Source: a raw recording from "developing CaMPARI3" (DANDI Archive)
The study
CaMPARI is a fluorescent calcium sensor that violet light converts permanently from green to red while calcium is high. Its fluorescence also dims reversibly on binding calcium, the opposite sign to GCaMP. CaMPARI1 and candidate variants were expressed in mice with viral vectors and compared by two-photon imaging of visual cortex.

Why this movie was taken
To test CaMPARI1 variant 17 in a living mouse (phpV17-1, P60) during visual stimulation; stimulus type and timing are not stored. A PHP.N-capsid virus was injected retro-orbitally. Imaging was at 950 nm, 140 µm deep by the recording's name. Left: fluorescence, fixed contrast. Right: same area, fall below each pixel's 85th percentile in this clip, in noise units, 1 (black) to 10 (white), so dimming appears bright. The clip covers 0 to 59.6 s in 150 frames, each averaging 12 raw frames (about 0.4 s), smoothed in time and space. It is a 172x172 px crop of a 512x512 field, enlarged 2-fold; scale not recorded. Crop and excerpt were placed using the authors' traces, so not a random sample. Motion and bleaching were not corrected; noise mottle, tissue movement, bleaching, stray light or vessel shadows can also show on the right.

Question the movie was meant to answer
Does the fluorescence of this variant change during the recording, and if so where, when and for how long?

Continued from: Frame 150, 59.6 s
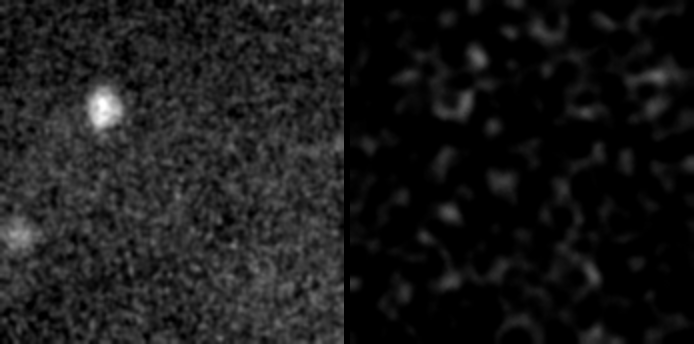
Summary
In this mouse visual cortex, neurons carry a CaMPARI1 variant. Spiking should admit calcium, which binds calmodulin and dims the unconverted sensor until pumps and exchangers clear it. One brightly labelled neuron dominates the scene. Its soma dims by up to 19% from about 0.8 to 5 s, stays bright for about 10 s, then dims by 13% from 16.0 to 18 s. The strongest episode starts near 24.4 s, stays 20-24% down from 25.6 to 28 s and is still 9% down at 31.2 s. A further drop at 32-34 s coincides with a thin process entering and leaving view, so a depth shift probably explains it. A slight dip near 42.8 s, a 12% drop at 48.4-53 s and an 18% drop from 57 s to the end follow. The fainter neuron often dims with it, clearly near 1.6, 25.6, 28, 33 and 49 s, though not at 16-18 s or 57-59 s. The bright soma repeatedly regains its brightness, so bleaching cost it little signal.

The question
The movie answers partly. Fluorescence does change, mainly at the bright neuron's soma: for about 4-5 s from 0.8 s, 2 s from 16.0 s, about 7 s from 24.4 s, 4-5 s from 48.4 s, and from 57 s to the end, unfinished. The whole soma loses light while hardly moving, so sideways shift is not the cause; a change in depth could be. The 26.8-28.4 s frames show the deepest drop, but the fainter neuron dims at its start and peak. The 58 s drop is shallower but not matched by the fainter neuron. The background also falls by about 1% several times, most clearly near 15.2 s, when the bright soma hardly changed; whether that is neuropil calcium, stray light or depth cannot be told. Without motion correction, a calcium-independent reference or stimulus times, neither calcium nor visual drive is proven.

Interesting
1. After its peak at 27.6 s, the third drop halves in about 2 s and is about a third of its peak size after 3.6 s. Parent CaMPARI1 unbinds calcium with a half-time near 2.4 s [PMC6202339], so the tail may be the sensor's rather than the neuron's. The drop ending at 18.4 s recovers faster than that, which makes it less secure as calcium. I am moderately sure of the time courses, unsure of their cause. Recording spikes electrically while imaging, and measuring this variant's kinetics, would separate them.

2. Weak drops sometimes look like a ring or U (16.4, 49.6, 59.6 s). Averaged over each episode, the centre dims almost as much as the rim, except at 48.8-50.8 s. A nucleus without sensor, a different optical slice or noise could each do this, and the displayed soma centre is partly saturated, so I am unsure. A nuclear marker, a calcium-independent fluorophore and depth stacks would test it.

3. The two neurons' fluorescence rises and falls together more than chance alignment would give, and this is only partly explained by the background. Shared visual or arousal-linked drive, or shared depth movement, could do it; confidence in the covariation is fairly high, in its cause low. Repeated, timed stimuli with a calcium-independent reference would test this.

